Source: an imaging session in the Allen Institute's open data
# One motor cortex neuron comes to burst at the start of trials, while four others fire together after some rewards

For twenty minutes, a mouse could earn water only through the activity of one neuron in its motor cortex. The neuron's bursts stayed smaller, on the whole, than those it had made at rest. What changed was their frequency and timing: from about six minutes in, they came at the start of more than half the trials.

The surrounding cells were doing things that the task never asked for. The busiest of them went quiet just as the chosen neuron fired. Another came to answer the start of a trial mainly when the previous trial had been rewarded. Four normally quiet cells erupted together about a second into drinking, but after fewer than half of the rewards, although the drop of water was always the same. Even this small sample of cortex holds different cells for waiting, acting, drinking and the end of drinking.

## The circuit and the task

Layer 2/3 of primary motor cortex combines input from sensory cortex, other frontal areas and the thalamus, and passes the result to the deeper layers that command movement. It is usually hard to say what any one of its neurons contributes. A brain-computer interface settles that question by decree: one cell, the conditioned neuron, is wired to the outcome.

Daie and colleagues (bioRxiv, 2026) found that mice learn this task within tens of trials and that the conditioned neuron changes more than most of its neighbours. They also found changes in local connectivity, concentrated in cells active before the trial begins.

Here the subject was a head-fixed, 16-week-old female whose excitatory neurons made the calcium indicator GCaMP6s. Its earlier training is unknown. Twenty cells chosen by the experimenter were followed 125 micrometres deep, in upper layer 2/3, at 19 images per second. They were recorded for four minutes at rest and then through 97 trials.

Each trial began with a water port withdrawing and a sound, together called the cue. Whenever the conditioned neuron's fluorescence exceeded a threshold, the port stepped closer, with a delay of about a tenth of a second. Nine steps, about 6 millimetres, within ten seconds brought it into reach, and a lick then released water. The next trial waited until the neuron had stayed below threshold for half a second. The mouse succeeded on 74 trials.

Unusually, the rig also triggered a pulse of blue light after every trial, typically lasting two seconds, during which nothing could be imaged. The mouse had received a virus that the records do not name, so the light may have been meant to manipulate the circuit. No trials went without it. This session therefore should not be taken as a sample of undisturbed learning.

Activity is given below as the percentage by which fluorescence exceeds a cell's own baseline, and changes in it as percentage points. A cell counts as active above 100%, when its brightness has doubled, so weaker firing goes uncounted. Such an episode in the conditioned neuron is called a burst. It presumably reflects many spikes.

## A few cells carry most of the activity

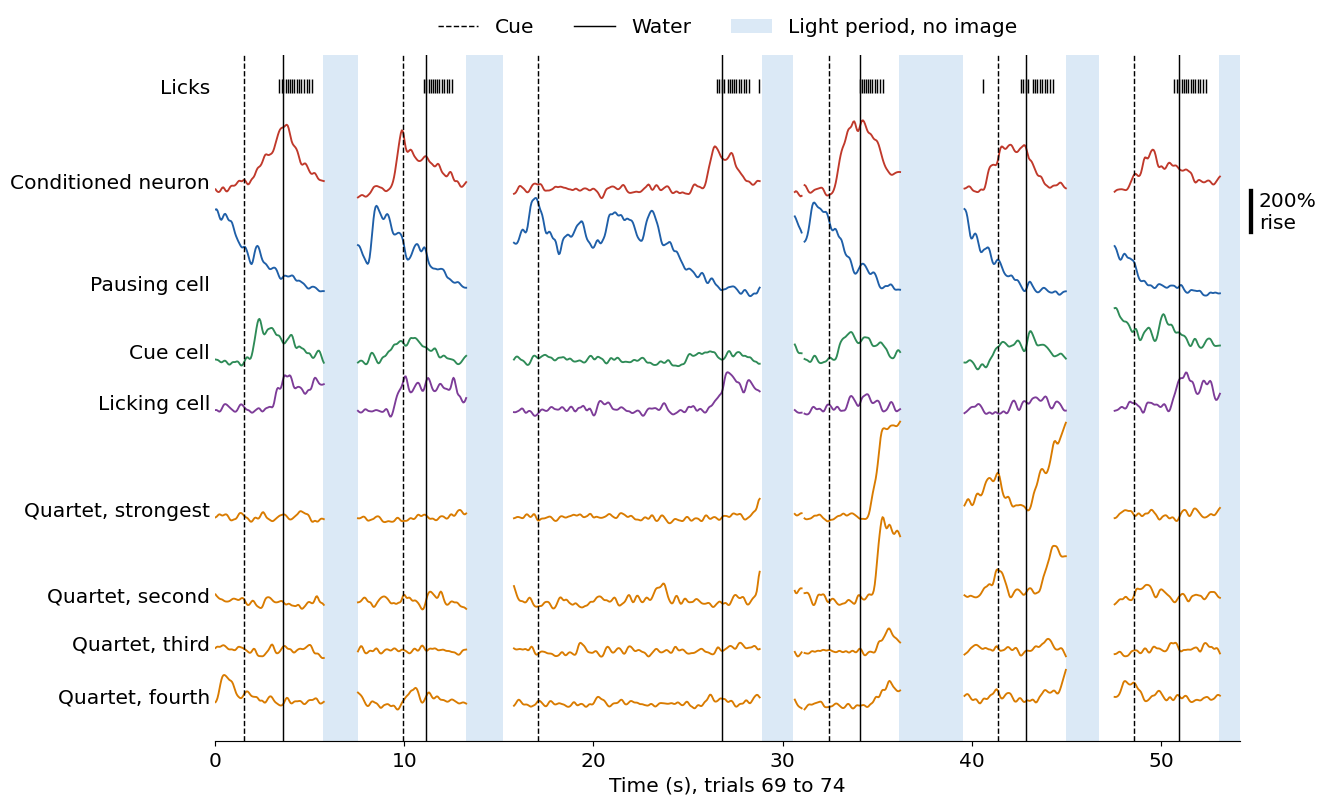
The figure shows eight of the cells over six successive trials, named for what they did. The third trial is a slow one: the pausing cell stays busy for several seconds, falls silent, and only then does the conditioned neuron burst. The quartet fires strongly after the fourth and fifth rewards, and hardly at all after the others.

Activity was very unequally shared. The median cell was active for 0.8% of the rest period and 3.6% of the task, and five cells accounted for 80% of all active time in the task. The cells were also largely independent, with a median correlation between pairs of 0.03 at rest and 0.07 in the task. Drinking recruited its own subset. Four cells, including the licking cell in the figure, rose by 27 to 47 points as the water arrived, while the median cell rose by 7.

The task largely kept the order seen at rest (rank correlation 0.78): four of its five busiest cells had been the four busiest beforehand. One of these, the cue cell, went from being active 6% of the time to 36%. The newcomer, active for only 2% of rest, was active for 64% of the first third of the task and then faded to 21% in the last third. Baseline brightness across the cells fell by about 11% during the task, which may explain part of that fading.

The likely reason for such sparseness is that inhibition holds most layer 2/3 neurons below firing threshold until their particular inputs arrive. A cell that looks nearly silent may simply be waiting for the right situation.

## The first improvement came from the apparatus

The mouse earned water on 7 of the first 15 trials and on 9 of the next 10. That looks like rapid learning, but around trial 16 the threshold was lowered, roughly halving its distance from the neuron's baseline. It was raised partway back by about trial 33.

The neuron's recorded activity, passed through the port's control rule, reproduces the outcome of 96 of the 97 trials, so one can ask what a different threshold would have delivered. At the lowest setting used, the activity of the first 15 trials would already have earned 14 rewards. Small fluctuations, including measurement noise, were enough to make the port creep into reach. The early jump in success requires no change in the brain.

A later change survives this test. Had the original, strict threshold stayed in force, the port would have arrived within 3.5 seconds on 2 of the first 25 trials and on 31 of the remaining 72.

## The conditioned neuron's bursts gathered at the start of the trial

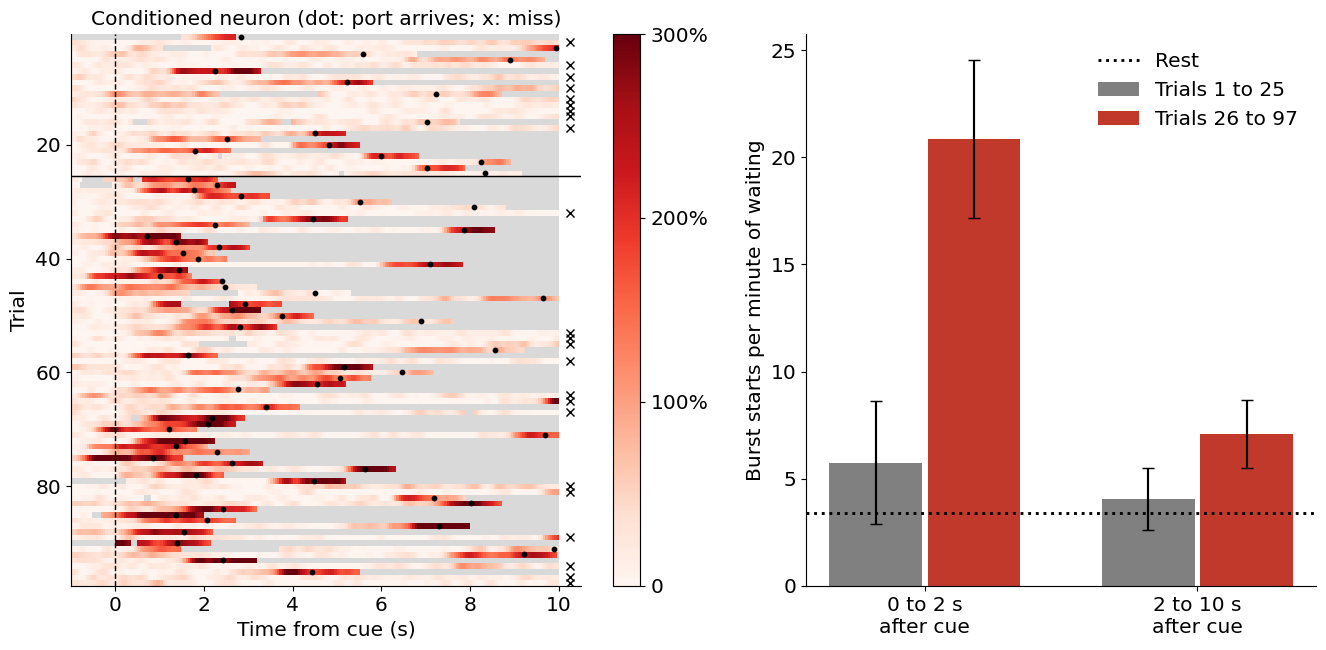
On the left, each row is one trial and red marks the conditioned neuron's activity; grey marks time after the reward or without a usable image. On the right is the rate at which a quiet neuron began a burst, with bars showing counting uncertainty.

One burst was usually enough. Bursts occurred on 70 of the 74 rewarded trials, and the port typically arrived 1.2 seconds later. The mouse's real problem was therefore to get a burst started.

At rest, the neuron began 3.4 bursts per minute of quiet. In the first 25 trials it did little better, and the cue hardly mattered: the rate was 5.7 per minute in the first two seconds and 4.1 afterwards. From trial 26 onward, the rate in the first two seconds was 21 per minute, against 7.1 later in the trial. A prompt burst, meaning one present within two seconds of the cue, occurred on 5 of the first 25 trials and on 41 of the next 72.

Promptness paid. Of 46 trials with a prompt burst, 45 were rewarded, with the port arriving after a median of 2.3 seconds. Of the other 51 trials, 29 were rewarded, after a median of 7.0 seconds.

Burst size changed much less. The median peak was 214% in the first 25 trials and 234% afterwards, reaching 270% in the final third. The eleven bursts seen from their beginning at rest were larger still, at 376%. The neuron was using an event it could already produce.

The gain was also concentrated in this cell. Its average activity just after the cue rose from 30% to 83%, while most of the other nineteen gained nothing and none more than about 14 points. That argues against general arousal or a brightening of the whole tissue. Nor did bursts seem to require the brain to shift under the microscope: 42 of 65 came with less than 2 micrometres of change in depth, estimated about once a second.

A simple rebound from the blue light fits poorly too. The early trials had the same light, and in later trials the neuron began only 7.5 bursts per minute between the light and the cue. Prompt bursts also occurred on 7 of the 10 later trials in which the cue came unusually long after the light, although the neuron's own bursting had caused nearly all those delays.

The skill stayed unreliable, with no prompt burst on 31 of the 72 later trials. The dividing line at trial 26 was drawn after the fact, and allowing for that, the evidence for a lasting step is only moderate (p = 0.009 if trials are independent, 0.03 to 0.05 allowing for streaks).

The probable mechanism is that input present at the start of a trial became better at setting off the burst. Local synaptic change, as Daie and colleagues propose, could do this. So could the mouse discovering a small movement that happens to engage the neuron.

## The busiest cell pauses when the conditioned neuron fires

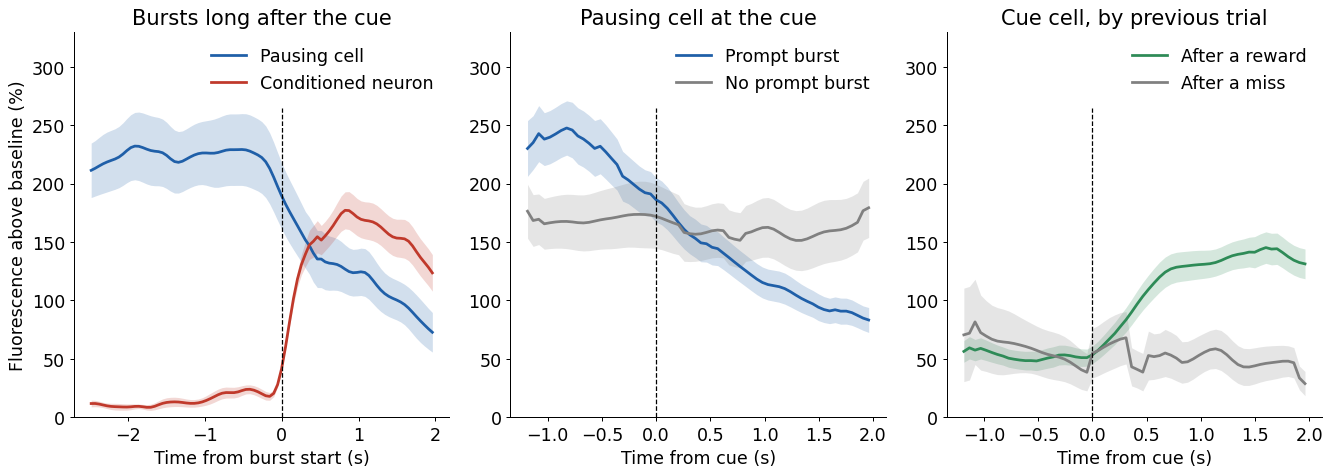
The left and middle panels show the pausing cell; shading gives the standard error. This neuron was the exception to sparseness, active for 69% of rest and 57% of the task. Its informative signal was falling silent.

The clearest cases are the 30 bursts that the conditioned neuron began more than 2.5 seconds after the cue, when the cue itself cannot explain the timing. Within a second, the pausing cell dropped from 225% to 136%. It fell on 25 of 29 measurable occasions, whereas at arbitrary moments of waiting it barely changed on average. The fall began together with the burst or slightly before it, and in most cases well ahead of the water. It continued through drinking, leaving the cell close to baseline about two seconds after the reward.

The same opposition appeared at the cue. On later trials with a prompt burst, the pausing cell fell by 104 points; on those without, by 7. It also started higher on prompt trials, but that explains only about a third of the difference. On those trials its average decline began before the cue, and 8 of the 41 prompt bursts were already under way when the sound came. The circuit may sometimes have anticipated the trial, which usually began a fixed time after the light.

Brain movement is a serious rival here, because this cell's brightness tracked the estimated depth of the tissue (correlation −0.68), although so bright a cell may itself sway that estimate. However, it still fell by 80 points during the 17 bursts in which depth changed by less than 2 micrometres, and no other cell dimmed with it. Movement may distort the pause but is unlikely to create it.

The two neurons were uncorrelated at rest (−0.04) and opposed in the task (−0.31). Rest contained few bursts, but this hints that they are not hard-wired antagonists. More probably a shared signal, marking the change from waiting to acting, excites one and recruits inhibition onto the other. There is a precedent in whisker motor cortex, where about half of layer 2/3 neurons reduce their firing as whisking begins (Sreenivasan and colleagues, Neuron, 2016).

## After a miss, the next cue falls flat

The right panel above shows later trials of the cue cell, which rose at the cue from early in the session. It was already correlated with the conditioned neuron at rest (0.43), which suggests that the two share inputs.

In the later part of the session, its response depended on what had just happened. After a rewarded trial it rose by 80 points. After a miss it did not rise on average, changing by −19 points (57 and 12 trials, p = 0.0001). Its starting level was similar in both cases. In the first 25 trials there had been no such difference: it rose by 45 points after rewards and 56 after misses.

The conditioned neuron followed suit. It burst promptly on 38 of 59 later trials that followed a reward, but on only 3 of 13 that followed a miss. A reward won without a prompt burst was followed by one 13 times out of 19, about as often as a reward won with it (25 out of 40). The circuit was thus not simply repeating its last pattern. The cue cell was not merely echoing the burst either, since its dependence on the previous outcome held on trials with no prompt burst.

One reading is that reward leaves the cortex responsive to the next cue for some seconds, perhaps through neuromodulators. Two plainer readings remain open. A lapse of engagement could cause both the miss and the weak response that follows. The port also withdraws farther after a reward, making that cue physically stronger, although this was equally true early on, when the cue cell made no distinction.

## Four cells fire together after some rewards

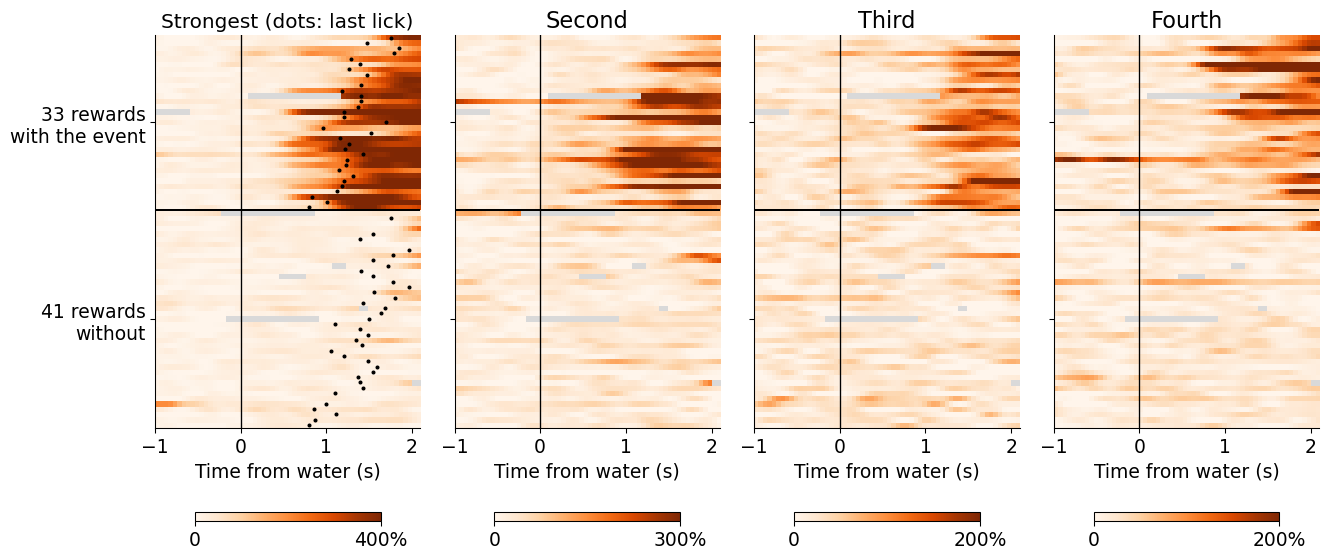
Each row is one reward, in the same order for all four cells. Rewards are split by whether the strongest cell fired, and run from early to late within each group.

After 33 of the 74 rewards, the strongest cell rose by a median of 330 points. After the other 41 it rose by 10. Its three partners made the same distinction, rising by 112, 83 and 74 points on the first kind of trial and by less than 10 on the second. All three joined about half of the events, and the four cells' responses correlated from reward to reward at 0.67 on average. With trials misaligned between cells, the best foursome in a thousand attempts reached only 0.34.

Little of this partnership was visible at rest, when the four were nearly silent and correlated at only 0.07 to 0.15. The strongest cell began 35 of its 42 large events in the two seconds or so after water, a window making up 17% of the usable recording.

The four do not appear to be one cell counted repeatedly, because their measurement noise was independent and each sometimes fired without the strongest. Four quiet comparison cells stayed flat during the events, which argues against a general glow from surrounding fibres. Estimated tissue depth was nearly the same with and without an event.

The quartet is a poor reporter of how the reward was won. It fired about equally often after trials with a prompt burst (19 of 45) and without one (14 of 29). It did, however, go with shorter drinking. The mouse licked a median of 11 times when it fired and 13 times when it did not, a small difference that holds after allowing for time in the session (p = 0.004). Some apparent failures may be late events hidden by the light period. But the strongest cell was still active when imaging resumed on only 3 of those 41 trials, compared with 10 of the 33 with a visible event.

A group that switches on together in this way probably shares a strong input, possibly amplified by connections among its members. My guess is that it accompanies an optional action near the end of drinking, such as bringing a paw to the mouth or shifting posture. No video was available to test this.

## The quartet came earlier as drinking shortened

The event typically began 0.9 seconds after the water, and on 26 of 33 occasions it began before the last lick. Its timing drifted. Across the three thirds of the session, its median onset moved from 1.3 to 1.1 to 0.6 seconds. Meanwhile the licking bout, over all rewards, shrank from 1.8 to 1.4 to 1.2 seconds.

It is tempting to call the quartet a signal to stop licking, but the evidence is mixed. It favoured short bouts, yet once the slow drift is allowed for, its onset bore almost no relation to the time of the last lick (correlation 0.08), although 33 events cannot exclude a moderate link. The drift in both may reflect a slow change in the animal, such as waning thirst or a more practised routine. A cell's response can thus shift by about half a second within twenty minutes without that cell having any control over the reward.

## What this session adds

These observations come from one mouse and twenty selected cells, so the proportions are not a census of motor cortex. They agree with published work in showing a fast change concentrated in the conditioned neuron. They add that, in this case, control consisted mainly of starting an existing kind of burst more often, above all just after the cue. That burst was part of a wider local transition in which another cell fell silent, and it came most readily after a success. Whether the change lay in local synapses, in distant inputs or in the mouse's movements remains unknown, as does the part played by the blue light.

